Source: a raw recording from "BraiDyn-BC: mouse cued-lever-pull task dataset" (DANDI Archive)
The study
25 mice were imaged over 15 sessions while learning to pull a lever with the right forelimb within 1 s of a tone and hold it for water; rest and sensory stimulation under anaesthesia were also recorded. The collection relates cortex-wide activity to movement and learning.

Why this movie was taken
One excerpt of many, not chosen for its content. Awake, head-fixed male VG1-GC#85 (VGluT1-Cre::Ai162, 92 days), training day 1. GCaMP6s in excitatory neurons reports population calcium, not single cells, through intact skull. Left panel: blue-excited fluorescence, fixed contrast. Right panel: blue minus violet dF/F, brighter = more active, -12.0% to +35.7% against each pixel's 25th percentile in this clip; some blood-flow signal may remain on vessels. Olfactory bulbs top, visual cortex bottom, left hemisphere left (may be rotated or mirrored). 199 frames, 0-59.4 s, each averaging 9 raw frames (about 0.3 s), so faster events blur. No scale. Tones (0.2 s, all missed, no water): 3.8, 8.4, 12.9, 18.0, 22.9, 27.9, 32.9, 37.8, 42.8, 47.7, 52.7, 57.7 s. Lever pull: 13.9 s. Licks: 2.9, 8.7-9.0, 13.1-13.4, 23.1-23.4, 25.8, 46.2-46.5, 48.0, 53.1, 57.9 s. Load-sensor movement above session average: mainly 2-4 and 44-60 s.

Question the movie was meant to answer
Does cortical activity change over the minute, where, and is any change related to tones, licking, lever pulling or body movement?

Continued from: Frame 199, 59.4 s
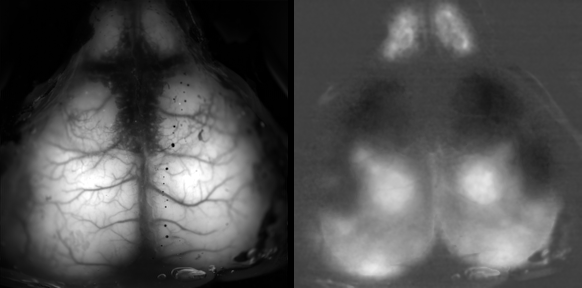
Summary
Excitatory neurons across dorsal cortex, coupled by callosal, corticocortical and thalamic loops, moved between a few recurring bilateral states. A frontal-lateral network, probably motor plus whisker or face cortex, ignited repeatedly (6.6, 7.8-8.4, 10.8-12.0, 15.9-17.4, 19.2, 30.6, 37.8-40.8 s), often without a scored event. It sometimes recruited retrosplenial cortex (12.0, 17.4 s) or gave way to cortex-wide activity (21.9, 35.7 s). Activity then often passed to medial somatosensory cortex, probably hindlimb and trunk, a limb-to-mouth band and visual cortex (9.0-9.3, 13.5-14.1, 23.7-24.3, 26.4 s), consistent with sensory feedback. Widespread quiet followed several active episodes (7.5, 9.9-10.2, 15.3, 27.6 s), probably through synchronised withdrawal of drive; the blue-excited signal itself falls in these. During flagged movement, medial somatosensory activity was strongest (3.3-3.9, 44.4-49.2, 51.3-52.2, 56.4-59.4 s), often with frontal and lateral cortex below reference, though violet subtraction supplies much of those late frontal dips. The olfactory bulbs brightened with body movement, probably through sniffing, independently of the frontal-lateral network.

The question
Partly answered. Cortical activity clearly changes across frontal, lateral, somatosensory, retrosplenial and visual cortex; compare 8.4, 35.7 and 59.4 s. Body movement has the best match: over 2 s bins the load sensor correlates by rank with the bulbs (0.89) and medial somatosensory cortex (0.7), and negatively with frontal cortex (-0.5). The medial link recurred in this mouse the next day and in another, resting mouse. It is not simply graded: medial cortex waned at 50.1 s and most cortex was quiet at 54.9 s during flagged movement. Limb, visual and bulb signals rise by about 3-8% after licks, more than expected by chance, but every lick before 44 s falls in a period of raised load-sensor movement, so licking and body movement cannot be separated. A backward spread without either (31.2-31.8 s) lacked the limb band and bulb rise. Tones show no response above chance on average, although jumps at 37.8 and 57.6 s share a frame with one. One pull (13.9 s), preceded by limb activity, cannot be judged. These are associations, without causal tests.

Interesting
1. The frontal-lateral network often reignites after quiet, sometimes twice, with retrosplenial cortex joining mainly the second burst (10.8-12.0, 15.9-17.4 s). This could reflect recovering excitability or repeated whisking. Recurrence: fairly sure; mechanism: low confidence, because a strong burst at 30.6 s lacked distinct retrosplenial strips. Test with whisker and pupil video, longer recordings and frontal silencing.

2. Body-visual and frontal-lateral activity oppose each other at times (19.2, 39.6, 45.6, 52.2, 59.4 s), yet coexist at 57.9 s. In other mice, running hyperpolarises whisker cortex while depolarising limb motor and, at onset, primary visual cortex (PMC5883328), so movement-dependent inhibition is possible. Pattern: moderately sure, since frontal cortex did not oppose movement in this mouse the next day; inhibition: unsure, because of the violet subtraction and percentile reference. Test with calcium-independent controls, interneuron imaging and thalamic silencing.

3. The bulbs follow movement but not the frontal-lateral network: bright as cortex quiets (9.9 s), low during widespread activity (35.7 s). In other awake mice bulb output rises with sniff bursts even without odour (PMC3610170). Dissociation: fairly sure; sniffing: moderate, and the movement link was weaker the next day. Test with nasal airflow recording and brief naris occlusion.

